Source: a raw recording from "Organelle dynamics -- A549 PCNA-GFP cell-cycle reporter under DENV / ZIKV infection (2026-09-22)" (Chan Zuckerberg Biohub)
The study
Live A549 human lung adenocarcinoma cells, endogenously tagged with PCNA-GFP, were left uninfected (well C2) or infected at MOI 5 with Dengue virus (C3) or Zika virus (C4), with 28 fields filmed per condition. Cells were seeded at 70,000 per well and imaged in 3D on the mantis label-free and light-sheet microscope.

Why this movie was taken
It is one field of the Zika well, part of a collection following organelle and cell-cycle markers under infection; it was not chosen for what it shows and may be uneventful. Left panel: PCNA fluorescence (white), a reporter of S-phase DNA replication foci. Right panel: label-free phase of the same field, one plane. No channel reports which cells are infected. There are 91 frames, 30 min apart, from 3 h to 48 h after infection, at 0.227 µm per pixel; no clock or scale bar is visible in the frames supplied. Fluorescence is a projection that may not span the full cell depth, shown with gamma 0.55 and fixed contrast; the brightest parts can saturate. Bleaching, drift and focus are uncorrected. Fields of one well can overlap, so they are not independent replicates.

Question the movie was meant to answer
Do PCNA signal, cell-cycle behaviour and cell appearance change over time in a Zika-exposed culture, and if so how, compared with uninfected and Dengue-exposed wells?

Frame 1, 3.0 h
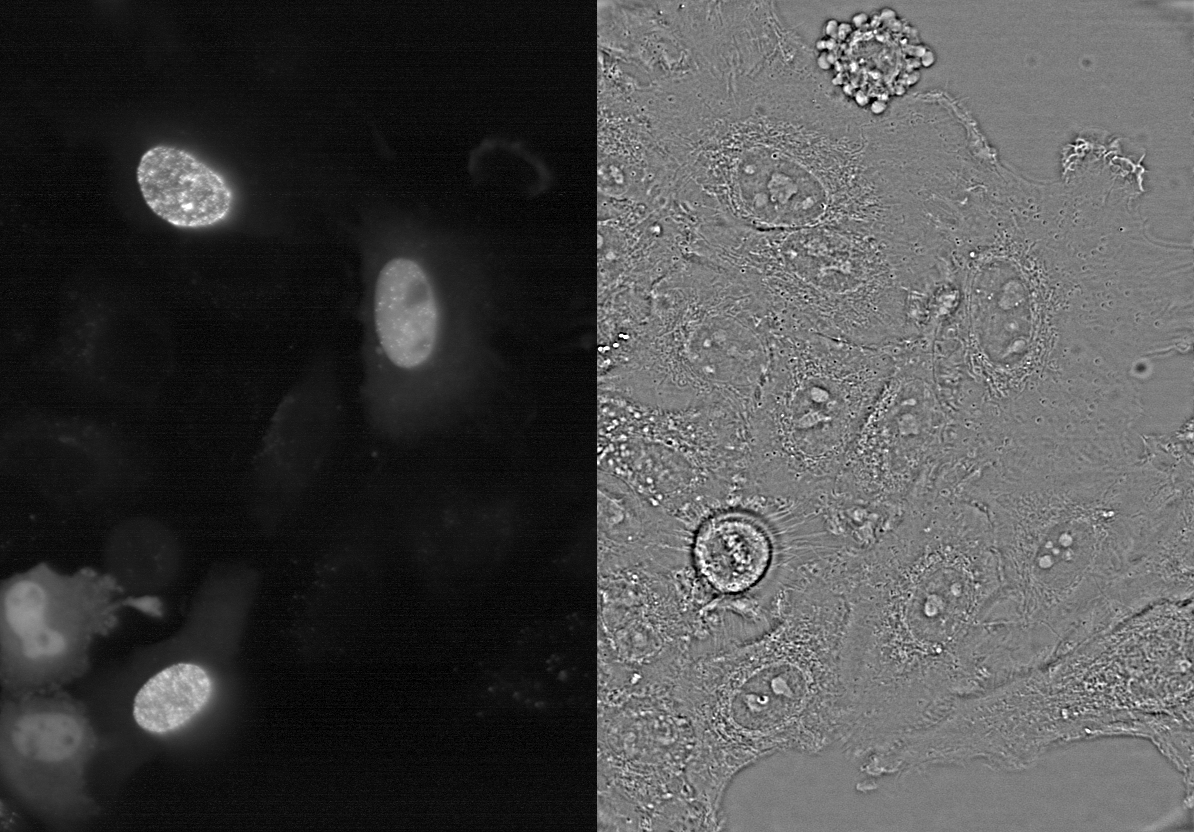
These are A549 lung carcinoma cells, a spread epithelial sheet with open substrate at its margins. PCNA is the sliding clamp that tethers DNA polymerase to its template. It is spread through the nucleoplasm outside S phase and gathers into foci at active replication sites, so its pattern reports cell-cycle stage. Zika replicates its RNA in the cytoplasm on remodelled ER. From other work, entry and early translation dominate at about 3 h, so the film asks whether DNA replication, division and cell form later change.

The culture is cycling asynchronously. Only a few cells carry bright PCNA, so most nuclei seen in phase cannot be staged. The upper-left nucleus is replicating, with dense foci and larger clusters suggesting mid-to-late S phase; the lower nucleus, with finer, crowded foci, is probably earlier in S. The right-hand nucleus has mostly diffuse PCNA, nucleolar gaps and sparse puncta, so it may be near an S-phase boundary. Two cells at the lower left have diffuse PCNA in nucleus and cytoplasm, without clear foci. Several dim cells, including an elongated one in the centre, already carry faint puncta beside their nuclei, probably autofluorescent lysosomes rather than PCNA. One rounded cell, held by retraction fibres around a central chromosome-like mass, is probably in mitosis. A heavily blebbed, rounded cell at the sheet's edge may be dying, although a living cell with weakened cortex or adhesion can bleb in the same way. Neither can be tied to infection, and flat neighbours keep distinct nucleoli and granular perinuclear organelles.

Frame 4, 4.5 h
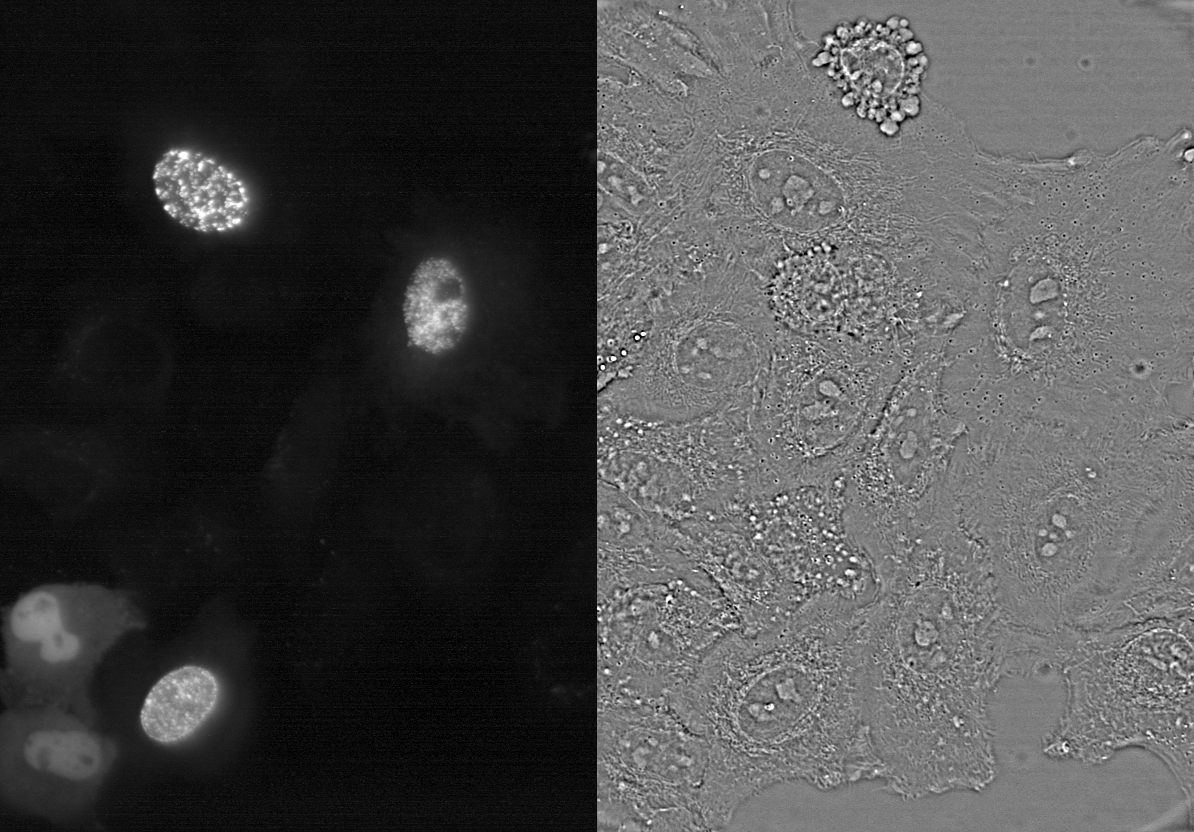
The right-hand cell has entered S phase: its mostly diffuse PCNA gathers into many foci by 3.5 h and stays punctate, showing that it was at the G1/S boundary. Origins are probably firing and clamps loading onto new forks, drawing on the diffuse nuclear pool. The upper-left cell moves further through S, its foci becoming brighter, coarser and more separate as replication probably shifts to later-replicating chromatin. The lower replicating nucleus changes little.

Division also continues. The rounded cell was indeed mitotic: it becomes two blebbing daughters by 3.5 h, which then flatten. Below the upper-left nucleus, a flat cell rounds and splits into a pair between 3.5 and 4.0 h, and the pair is already respreading at 4.5 h. A third cell, at the right edge, rounds and respreads, probably after mitosis, though no sister is clearly seen. The daughters' very dim PCNA suggests low reporter level.

Neither replication entry nor cytokinesis is blocked this early, but these cells' infection status is unknown.

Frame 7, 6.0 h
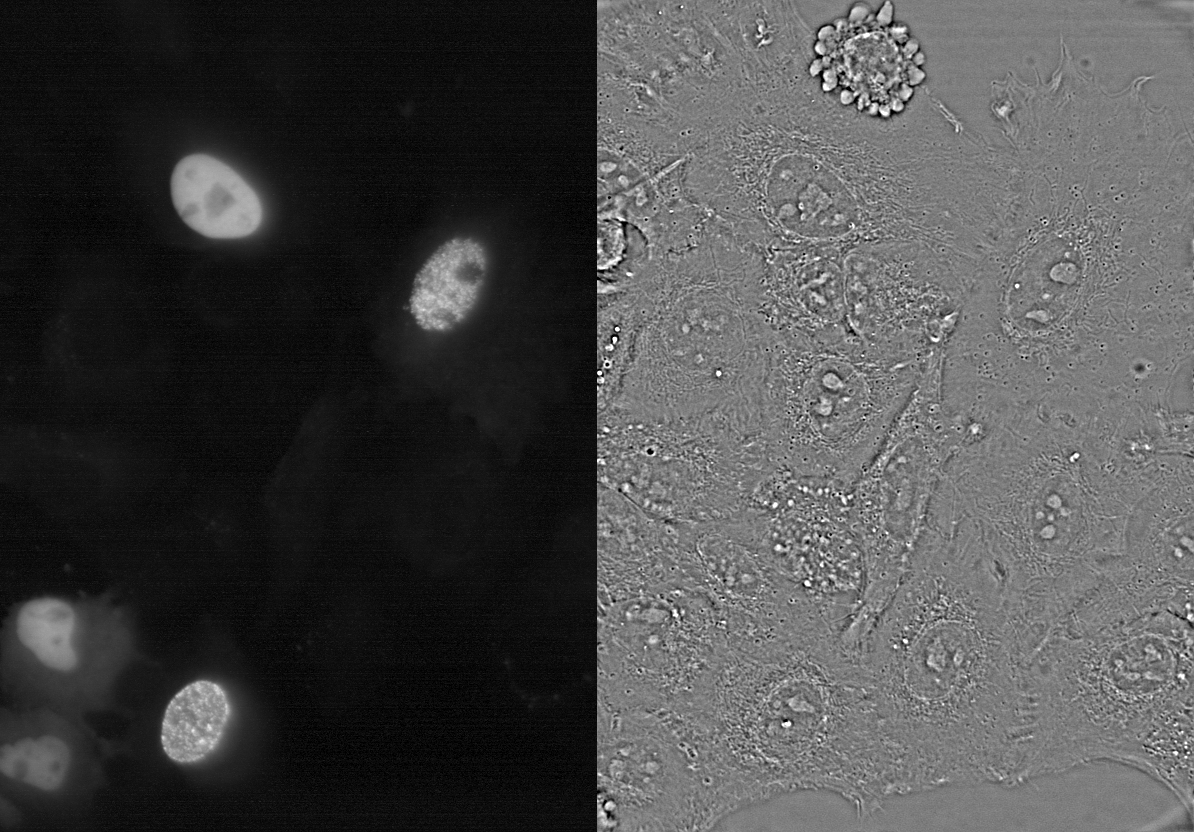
The upper-left cell finishes DNA replication and enters G2. At 5.0 h its PCNA is concentrated in fewer, larger and well-separated clusters, as expected when the last heterochromatin domains replicate. By 5.5 h PCNA fills the nucleoplasm evenly except for the nucleoli, with barely a residual speck, and it stays that way. The bright, even nuclear signal suggests that clamps were released rather than destroyed. In other work the ATAD5 complex unloads PCNA from finished DNA (PMC6546911), so this is probably its work at the last forks.

The right-hand cell keeps its dense, fine foci, consistent with early S. The lower replicating cell's foci become somewhat more distinct, so it is probably advancing slowly. The lower-left pair remains diffuse.

The recent daughters beneath the G2 cell flatten and show separate interphase nuclei. Sheet-edge cells spread into open substrate at the upper right and close the lower-right gap. The blebbed cell stays attached and keeps its size, still blebbing after 3 h without condensing, so its death is not established.

S phase can therefore be completed in this Zika-exposed well, though this cell may be uninfected.

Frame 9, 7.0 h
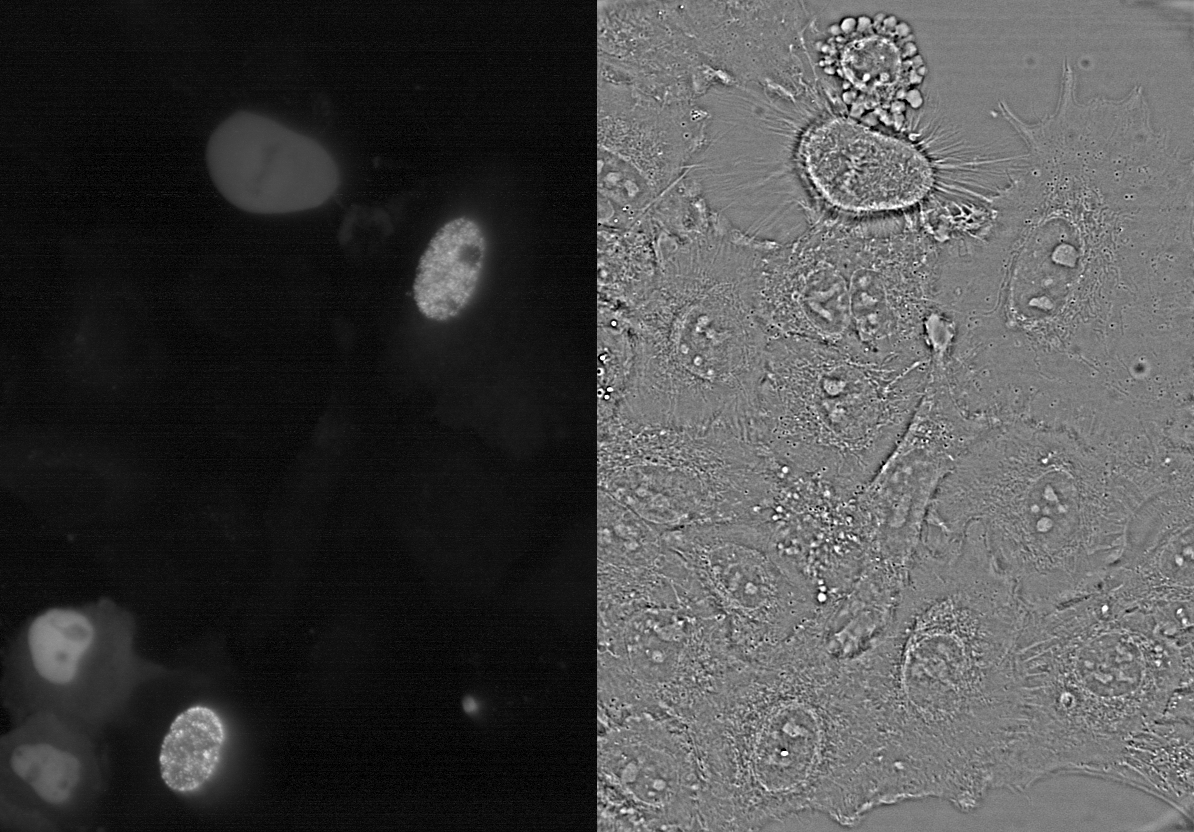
The upper-left cell leaves G2 and enters mitosis. At 6.5 h its PCNA is still nuclear, with clear nucleolar gaps. By 7.0 h the cell has rounded up, held by retraction fibres, and PCNA fills the cell body at much lower brightness. The nuclear envelope has therefore broken down, diluting the nuclear pool into the cytoplasm, so the dimming need not mean degradation. A faint PCNA-poor bar, matched by a band in phase, is probably condensed chromosomes aligning at the metaphase plate and excluding the unloaded clamp. CDK1–cyclin B probably drove these changes. Only 1–1.5 h separate the loss of foci from mitosis, a short G2, with no sign of G2 arrest in this cell.

The lower replicating cell now has brighter foci along the nuclear rim, suggesting mid-S replication of peripheral heterochromatin. The right-hand cell keeps fine, early-S foci, and the lower-left pair stays diffuse. The blebbed cell remains attached beside the mitotic one. Infection status is still unknown.

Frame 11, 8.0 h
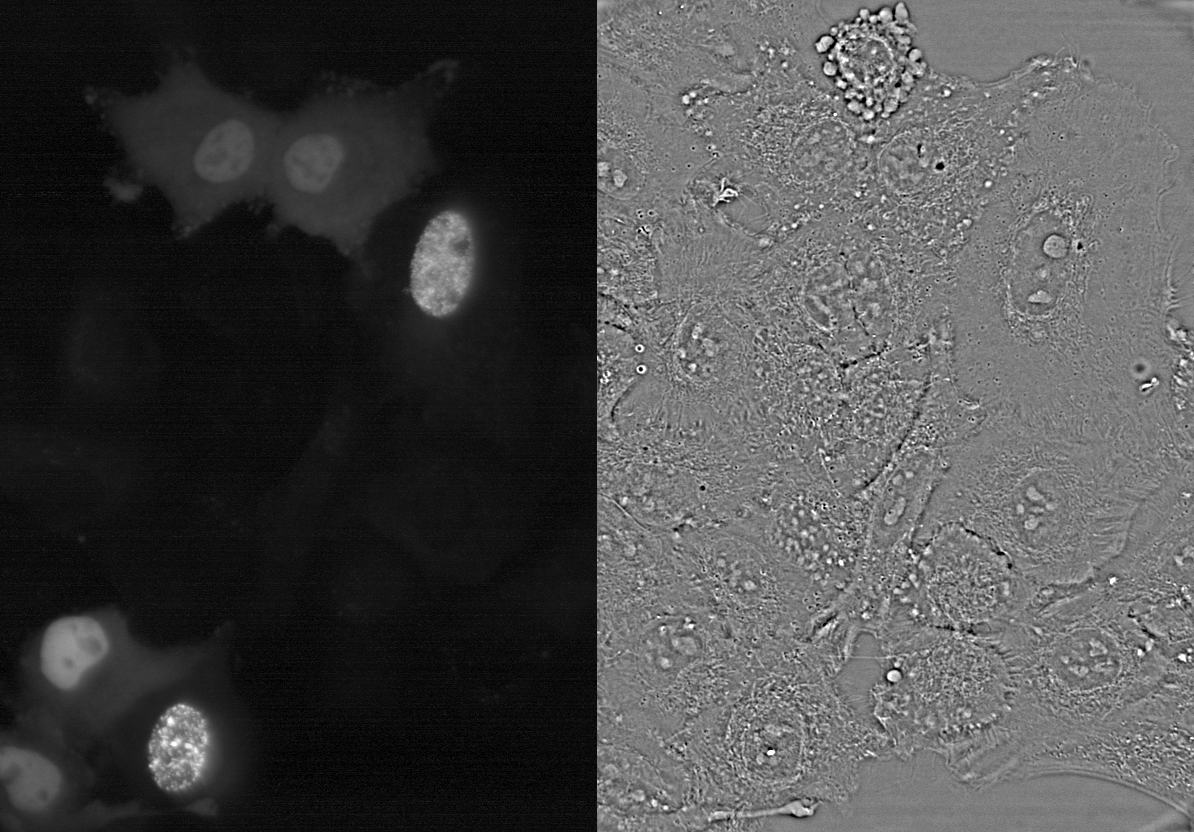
The mitotic cell completes division, confirming the metaphase reading. By 7.5 h two daughters are spreading with blebbed edges, and PCNA is only slightly brighter in their nuclei than in their cytoplasm. By 8.0 h the nuclei stand out more, with small gaps that are probably reforming nucleoli. The rebuilt envelopes are therefore probably re-importing the PCNA dispersed at mitosis. No foci are present, as expected for early G1. The lower-left pair, with diffuse PCNA in nucleus and cytoplasm, may likewise be in G1.

Two dim-PCNA cells also enter mitosis. Flat at 7.0 h, both are round at 7.5 h, the central one with a metaphase plate. By 8.0 h the lower one has become two respreading daughters; the central one has flattened and probably divided, though its sisters are hard to separate. Neither shows a prolonged mitotic arrest.

The lower replicating cell gathers its foci into brighter, coarser clusters, moving toward later S, while the right-hand cell keeps its fine pattern. No cell other than the blebbed one shows signs of death, and that cell has now blebbed for 5 h without shrinking, which is slow for apoptosis.

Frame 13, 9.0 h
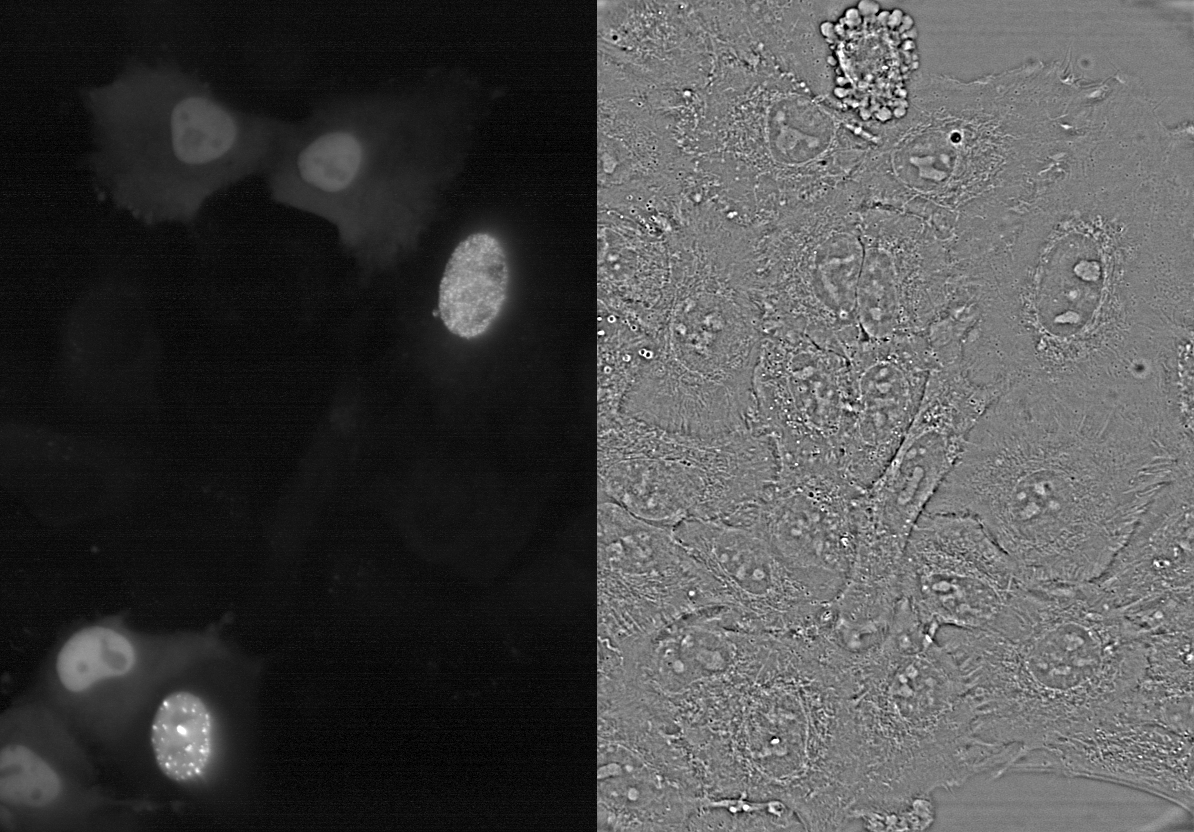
The lower replicating cell reaches the end of S phase. Its crowded PCNA clusters at 8.0 h are still bright at 8.5 h, but by 9.0 h only a few large, separate ones remain on an even nucleoplasmic background. Most forks have therefore probably finished and released their clamps, leaving the last heterochromatin domains to replicate, as the first cell's did at 5.0 h. This cell has been replicating for at least 6 h. The right-hand cell keeps dense, fine foci more than 5 h after S entry, so it is either slow or the projection hides a gradual shift.

The upper daughters move into G1: their nuclei enlarge, PCNA contrast over the cytoplasm rises and nucleoli merge into larger bodies, consistent with continuing nuclear import and resumed ribosome production. The central mitotic cell did divide, since two adjacent interphase nuclei are now distinct. The lower dim daughters also flatten and re-form nucleoli, so post-mitotic recovery remains intact in these cells.

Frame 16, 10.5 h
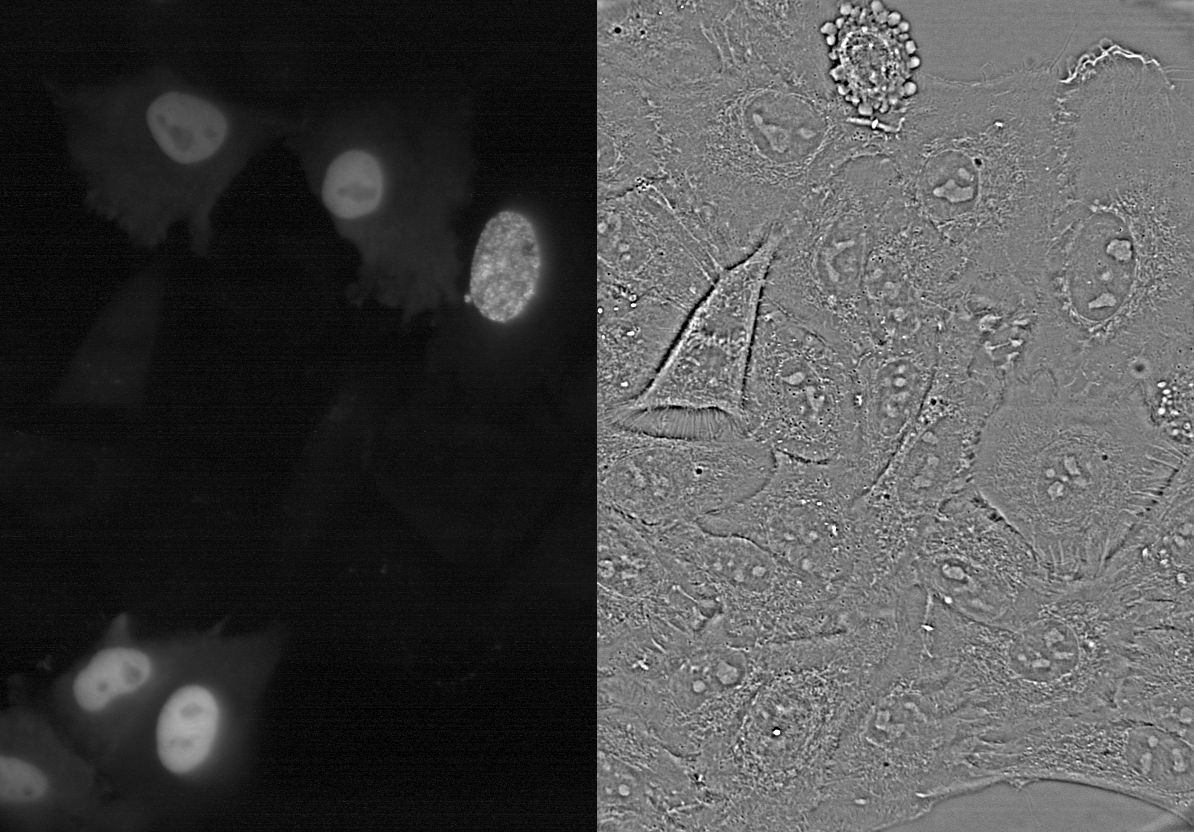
The lower replicating cell completes S phase and enters G2. Its last large PCNA clusters shrink to faint specks by 9.5 h, and by 10.0 h PCNA is bright and even around the nucleoli, again suggesting release of clamps rather than their loss.

The right-hand cell now advances: its fine foci coarsen into uneven patches from 9.5 to 10.5 h, probably moving from early toward mid-S, so it is slow rather than stalled. A small PCNA-positive body beside this nucleus persists throughout; it may be a micronucleus or nuclear bud. The cell spreads a thin lamella with a ruffled edge into open substrate.

A flat, dim-PCNA cell on the left contracts abruptly between 10.0 and 10.5 h. It loses its distinct nucleus and nucleoli while faint PCNA fills the cell body, so it is probably entering mitosis, though still angular and anchored by retraction fibres.

The upper daughters stay focus-free, with enlarging nuclei, consistent with G1.

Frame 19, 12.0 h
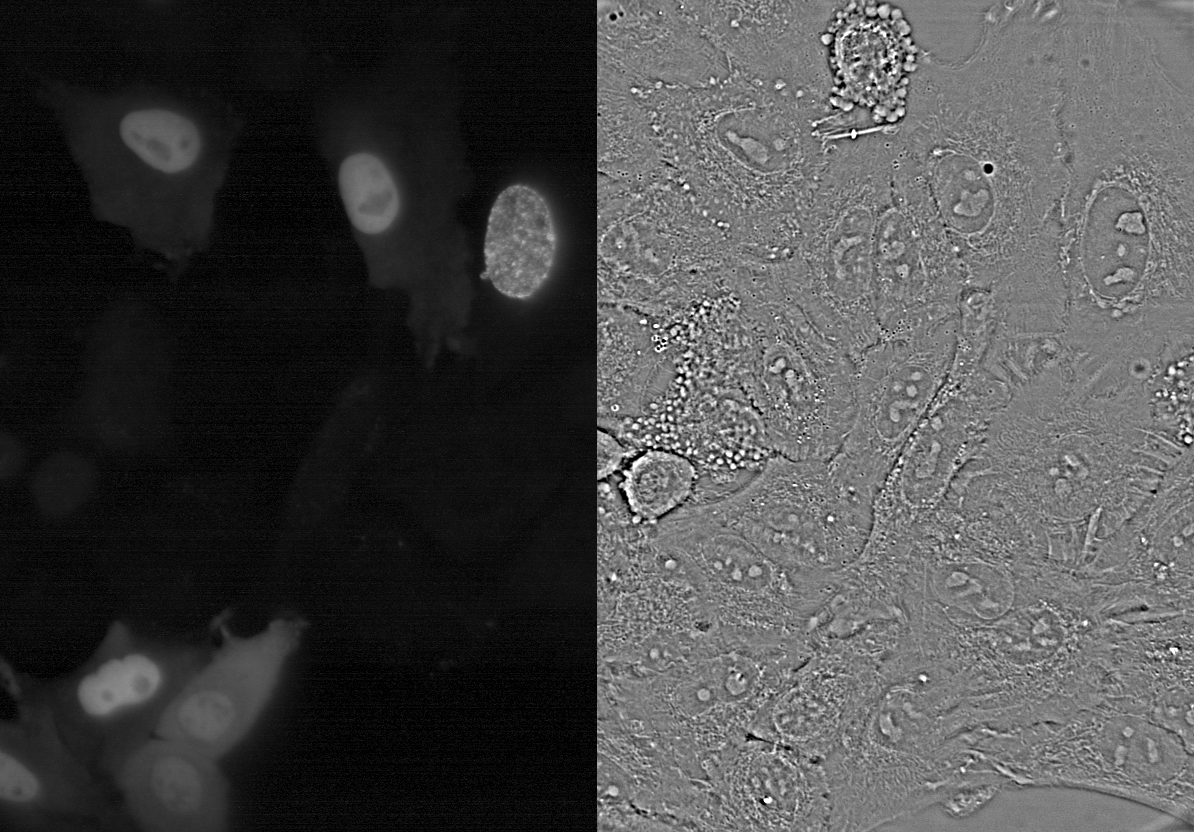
The lower G2 cell enters and completes mitosis, as the first replicating cell did. By 11.0 h it has rounded and PCNA floods the cell body around a dark bar, probably the metaphase plate excluding the clamp. By 11.5 h it has become two daughters, and by 12.0 h these are spreading, with PCNA only slightly enriched in the reforming nuclei, consistent with early re-import. G2 again lasted only about 1 h, so neither tracked cell shows a G2 delay.

The contracting left cell was indeed mitotic: two blebbing daughters appear at 11.0 h and flatten by 11.5 h amid refractile granules, perhaps retracted blebs or vesicles. The cell below then contracts and yields an adjoining rounded pair by 12.0 h, probably daughters. A third, at the left edge, contracts at 11.5 h, but its outcome is unclear.

The right-hand cell's patches become more distinct and gather partly at the nuclear rim, supporting mid-S. The upper daughters remain focus-free. Division thus continues at 12 h, in cells of unknown infection status.

